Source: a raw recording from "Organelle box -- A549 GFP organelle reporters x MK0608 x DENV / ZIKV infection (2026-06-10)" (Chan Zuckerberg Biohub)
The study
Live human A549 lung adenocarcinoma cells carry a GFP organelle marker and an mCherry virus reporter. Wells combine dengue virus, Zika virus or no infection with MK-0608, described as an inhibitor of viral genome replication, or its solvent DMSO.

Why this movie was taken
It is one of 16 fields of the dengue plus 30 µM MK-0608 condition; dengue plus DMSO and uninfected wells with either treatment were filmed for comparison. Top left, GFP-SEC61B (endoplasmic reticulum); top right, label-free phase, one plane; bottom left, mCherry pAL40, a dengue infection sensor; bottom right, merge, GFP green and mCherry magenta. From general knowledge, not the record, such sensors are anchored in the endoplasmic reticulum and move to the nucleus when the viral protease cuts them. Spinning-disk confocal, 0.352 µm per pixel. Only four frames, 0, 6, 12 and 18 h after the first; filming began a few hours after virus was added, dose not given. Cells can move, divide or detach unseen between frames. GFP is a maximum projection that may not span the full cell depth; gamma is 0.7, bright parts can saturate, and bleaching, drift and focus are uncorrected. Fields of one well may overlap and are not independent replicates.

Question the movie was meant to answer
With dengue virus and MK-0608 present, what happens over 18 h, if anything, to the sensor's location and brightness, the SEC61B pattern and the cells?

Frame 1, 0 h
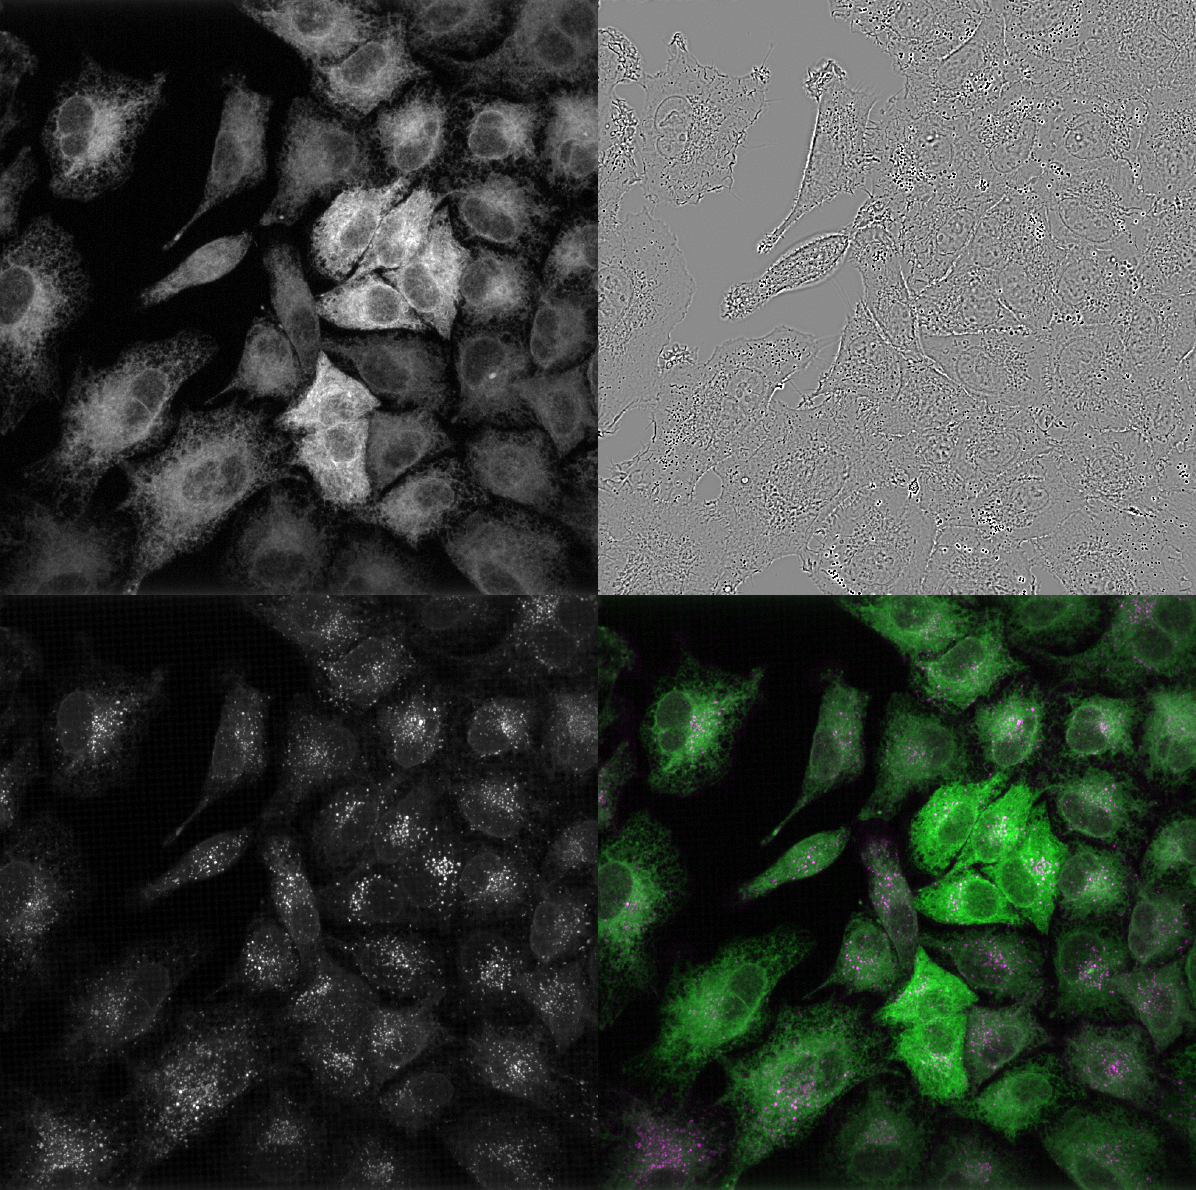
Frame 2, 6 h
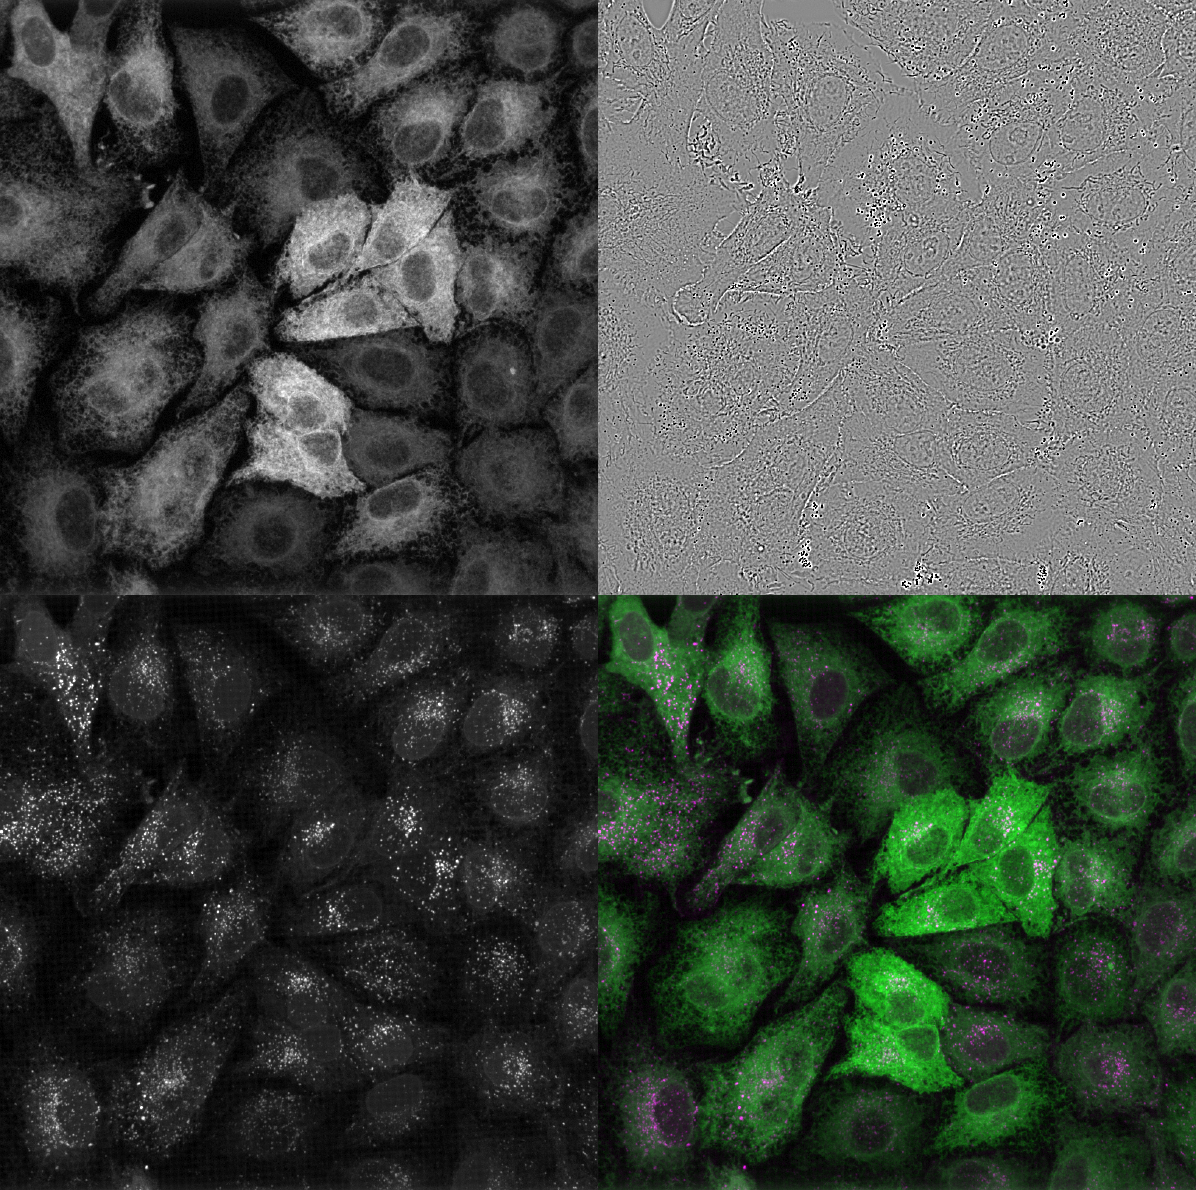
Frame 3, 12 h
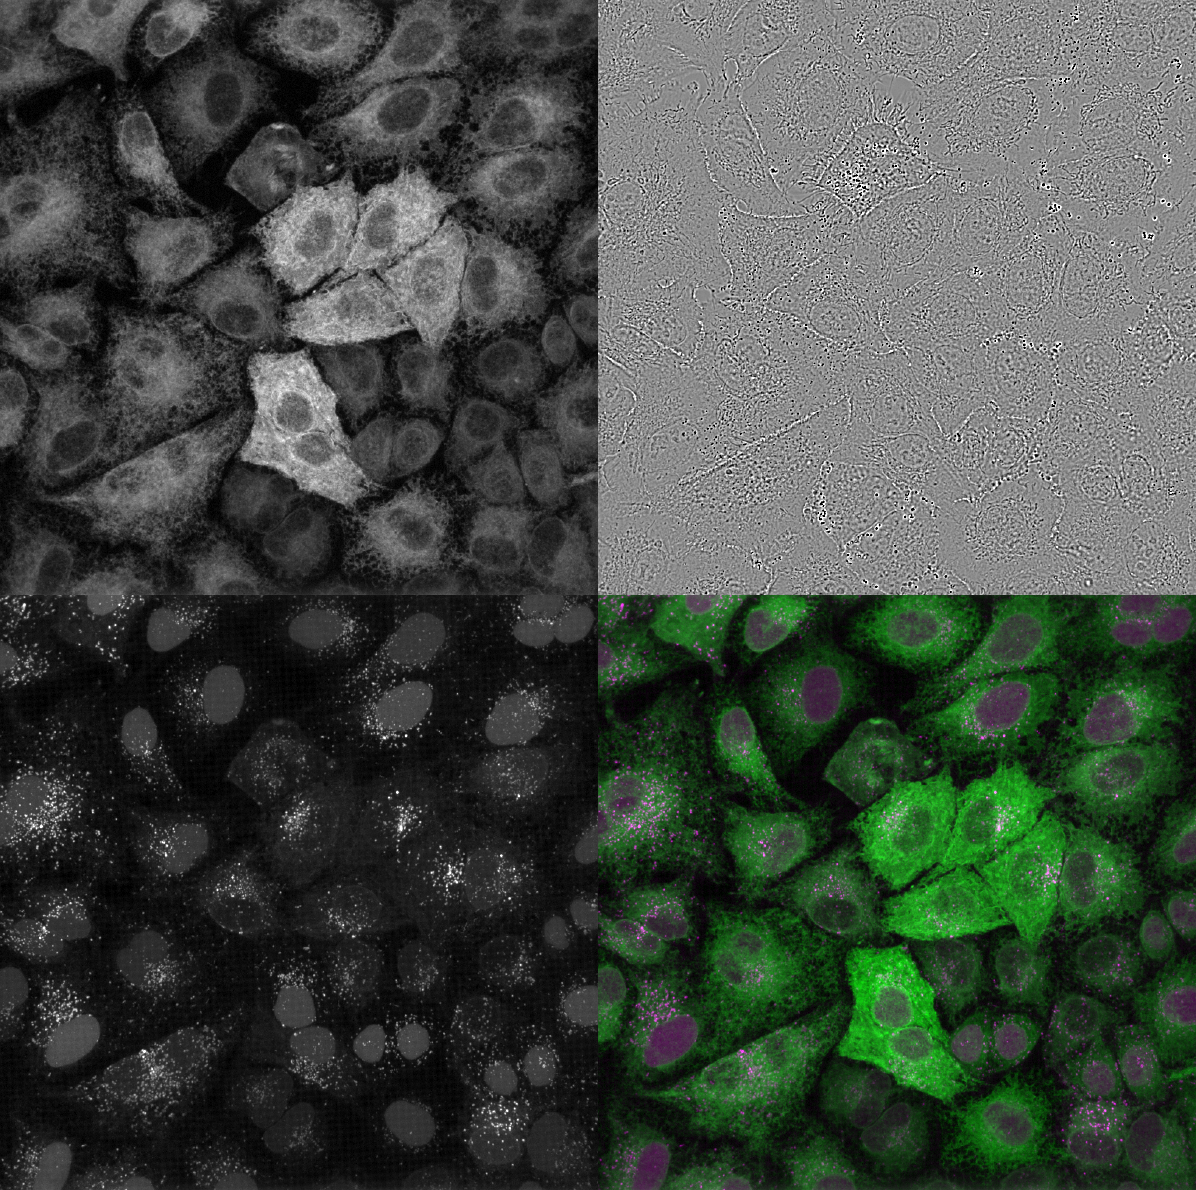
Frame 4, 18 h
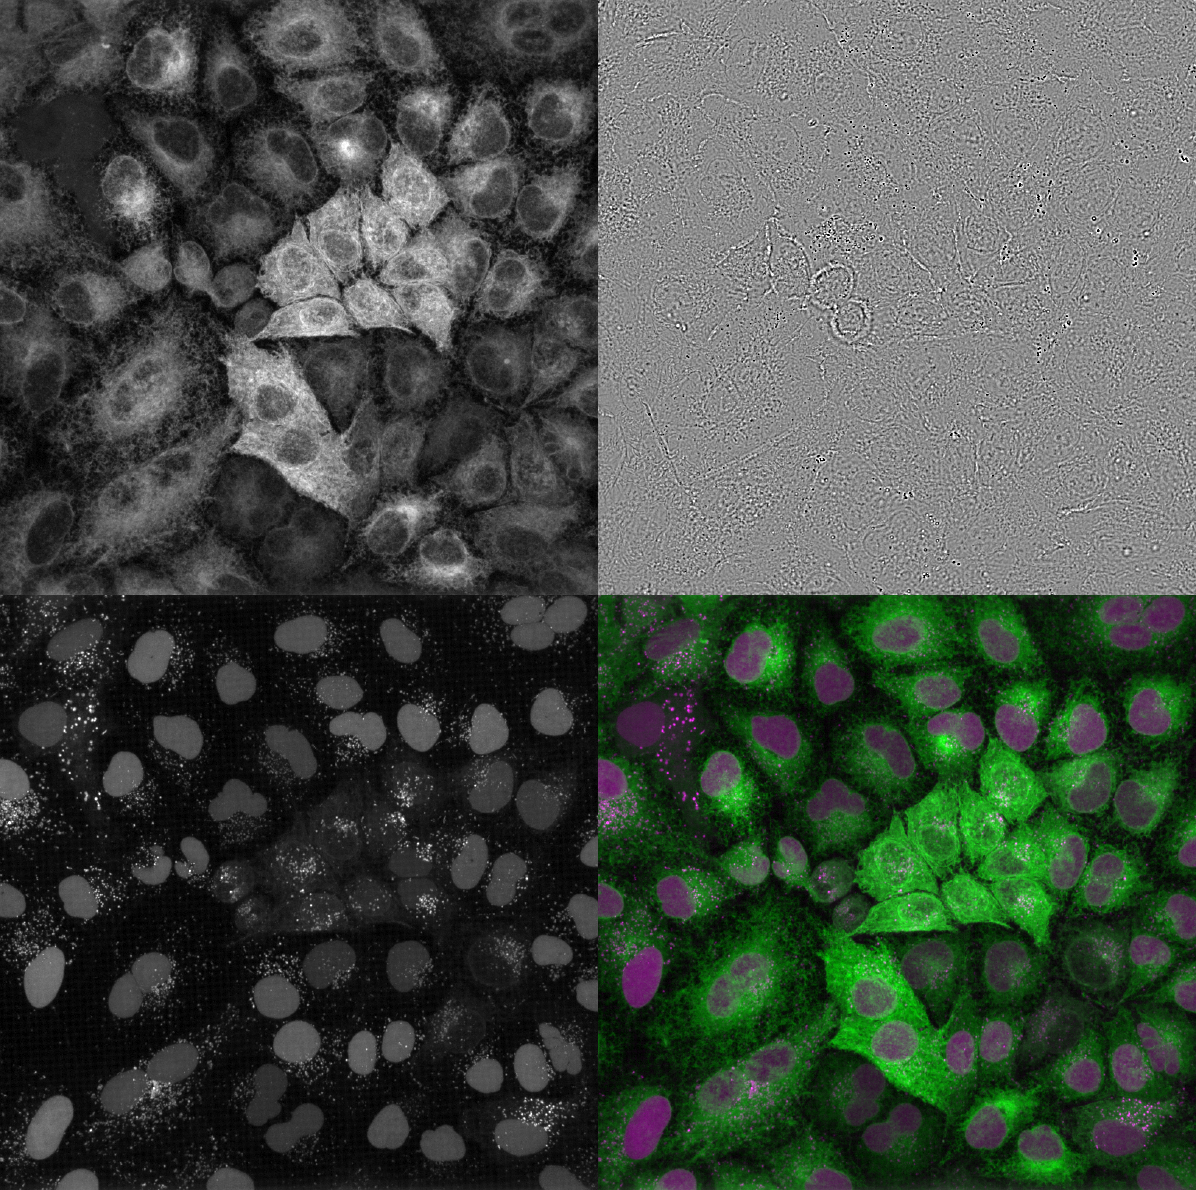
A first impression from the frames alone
Sensor cleavage nearly catches up under MK-0608 while dense juxtanuclear ER stays rare. By 18 h filled nuclei are almost as numerous as in the DMSO dengue fields, yet only about six cells hold dense SEC61B beside the nucleus, against about 25 per DMSO field. The two readouts therefore come apart. Inference: little protease may be enough to cut the sensor, while ER reorganisation needs more viral protein or RNA copying. A plain time lag could also explain it, since dense ER may simply follow conversion by several hours.

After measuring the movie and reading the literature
Dengue sensor trips under drug; ER clumps lag
In two fields with a drug that blocks copying of the dengue genome, 84 nuclei showed the signal of viral protease by 18 hours but only 9 of them had a dense clump of endoplasmic reticulum alongside, against 55 of 89 in two undrugged fields at 12 hours, when the sensor signal was similar.

Dengue virus makes one long protein that its own protease cuts, and it gathers the endoplasmic reticulum (ER) into a dense body beside the nucleus. The sensor reports the first, GFP-SEC61B the second. The reader claimed that with MK-0608 the sensor nearly catches up while dense ER stays rare.

What could not be tested comes first: viral protein and RNA were not measured, there is one well per condition, and frames are 6 h apart. Mechanism is therefore inferred.

The observation holds. In the main field 50 nuclei are converted at 18 h, against 53 and 51 in two DMSO dengue fields; a second drugged field reaches only 34. Nuclear signal under drug at 18 h resembles DMSO at 12 h. Dense ER among converted nuclei is 5/50 and 4/34 with drug, against 27/45 and 28/44 in DMSO at 12 h and 31/53 and 26/51 at 18 h. The two uninfected fields opened show neither change as a field-wide pattern. The bodies are obvious by eye in DMSO. Maximum projection could shift the score with cell height but is unlikely to create this contrast.

The reader allowed a simple lag. In 48 pairs matched on sensor level, 6 drugged and 28 DMSO cells were dense. Of linked nuclei converted by 12 h under drug, 2/30 were dense 6 h later; of DMSO nuclei newly converted at 12 h, 15/30 were. This is weaker with other scores: 11/30 v 20/30 and 10/30 v 17/30. Some DMSO cells were already faintly nuclear at 6 h, and a bound from counts alone is clear in only one of two DMSO fields. Within each arm the ER score also rises with the sensor. So a fixed delay is less likely, not excluded.

Inference: infection runs slower, not just later. A cumulative, catalytic sensor needs little protease, while ER gathering needs more viral protein, so slow accumulation stretches the interval. The nearest paper opened shows a similar reporter and ER signal rising together in untreated dengue infection. Others show NS proteins driving ER gathering and membrane remodelling without RNA replication, which argues against, but does not exclude, a need for RNA copying here.

I found no print report of a polymerase inhibitor separating the two readouts in live dengue-infected cells; only open literature was searched. What is new is narrow: a split seen in two fields of one drugged well. In these fields the sensor alone would have understated the drug's effect at 18 h. The split is measured; its likely cause is ordinary and untested.

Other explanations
1. PURE TIME SHIFT, same delay from conversion to dense ER in both arms. FOR: both readouts are later under drug, a few dense cells appear at 18 h, and looser scores narrow the time-since-conversion test. AGAINST: matched-level and linked tests keep the same direction at every setting tried. About 15%. The reader's refutation (equal delay) was not seen but 6 h sampling cannot exclude it.
2. RNA COPYING OR ITS RNA ITSELF NEEDED, beyond protein amount. FOR: fits the movies equally well. AGAINST: tick-borne encephalitis virus NS proteins remodel ER without RNA replication and a plasmid makes dengue vesicle packets without replication, though at induced expression and by electron microscopy. About 12%. Untested here.
3. DRUG ACTS ON HOST ER or on GFP-SEC61B. FOR: drug present throughout; could block gathering only in infected cells. AGAINST: ER looks ordinary in the one uninfected drugged field opened. About 5%.
4. WELL, DOSE, DENSITY, PROJECTION OR SCORING. FOR: one well per condition; maximum projection; score-dependent size of effect. AGAINST: two fields per arm agree and the contrast is visible unmeasured. About 8%.
5. SENSOR ENTERS NUCLEI WITHOUT PROTEASE. AGAINST: 0-2 converted nuclei per uninfected frame. Under 1%.

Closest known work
NEAREST: PMC9640912 (opened): FlavER, an ER-anchored protease-cut reporter with an ER marker, live dengue in U2OS cells. Same: reporter enters nuclei from about 8 h, half-maximum about 14 h, and perinuclear ER brightens in correlation with it; cleavage scales with NS3. Differs: no replication inhibitor in the passages read; the readouts are reported as correlated, not separated. LEFT AS NEW: only that, in two fields under MK-0608, the sensor converts while dense ER stays rare.
PMC10754076 (opened): flaviviruses gather ER into perinuclear main replication compartments driven by NS proteins; bortezomib and a lipid-synthesis inhibitor reduce them. Differs: mostly Zika; no polymerase inhibitor or protease sensor in passages read.
PMC6714791 (opened): tick-borne encephalitis virus NS proteins remodel ER without RNA replication. Differs: induced expression, no drug or sensor time course.
PMC8540793 (opened): dengue vesicle packets from a replication-independent plasmid; VCP inhibitors reduce them while NS3 is unchanged. Same: viral protein and ER change separate under a drug. Differs: host-factor inhibitor, electron microscopy.
PMC4862633 (opened): MK-0608 (7DMA) against Zika acts at the onset of RNA synthesis and suppresses antigen at high dose. Differs: no ER or protease readout.
PMC11915877, PMC7708840, PMC5697845, PMC7600424: abstracts only.

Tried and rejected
A first red-only segmentation merged puncta with nuclei and was dropped. A strict level-set version missed lobed and touching nuclei. One run failed on a software attribute. Finding all unconverted nuclei from GFP was incomplete, so I report counts of converted nuclei and dense fractions among them, not fractions of all cells; the uninfected baseline (89 nuclei found as GFP holes) is therefore not drawn exactly like the converted set. Patch/own-cytoplasm ratio and coefficient of variation were inflated by gaps and dim cells; kept as counter-checks and reported. Whole-field bright-ER area is confounded by a GFP-bright clone in D1_8. The count-only bound against a fixed delay holds clearly in C1_12 only. Folders for some unopened movies were on disk; I did not use them because the limit is five.

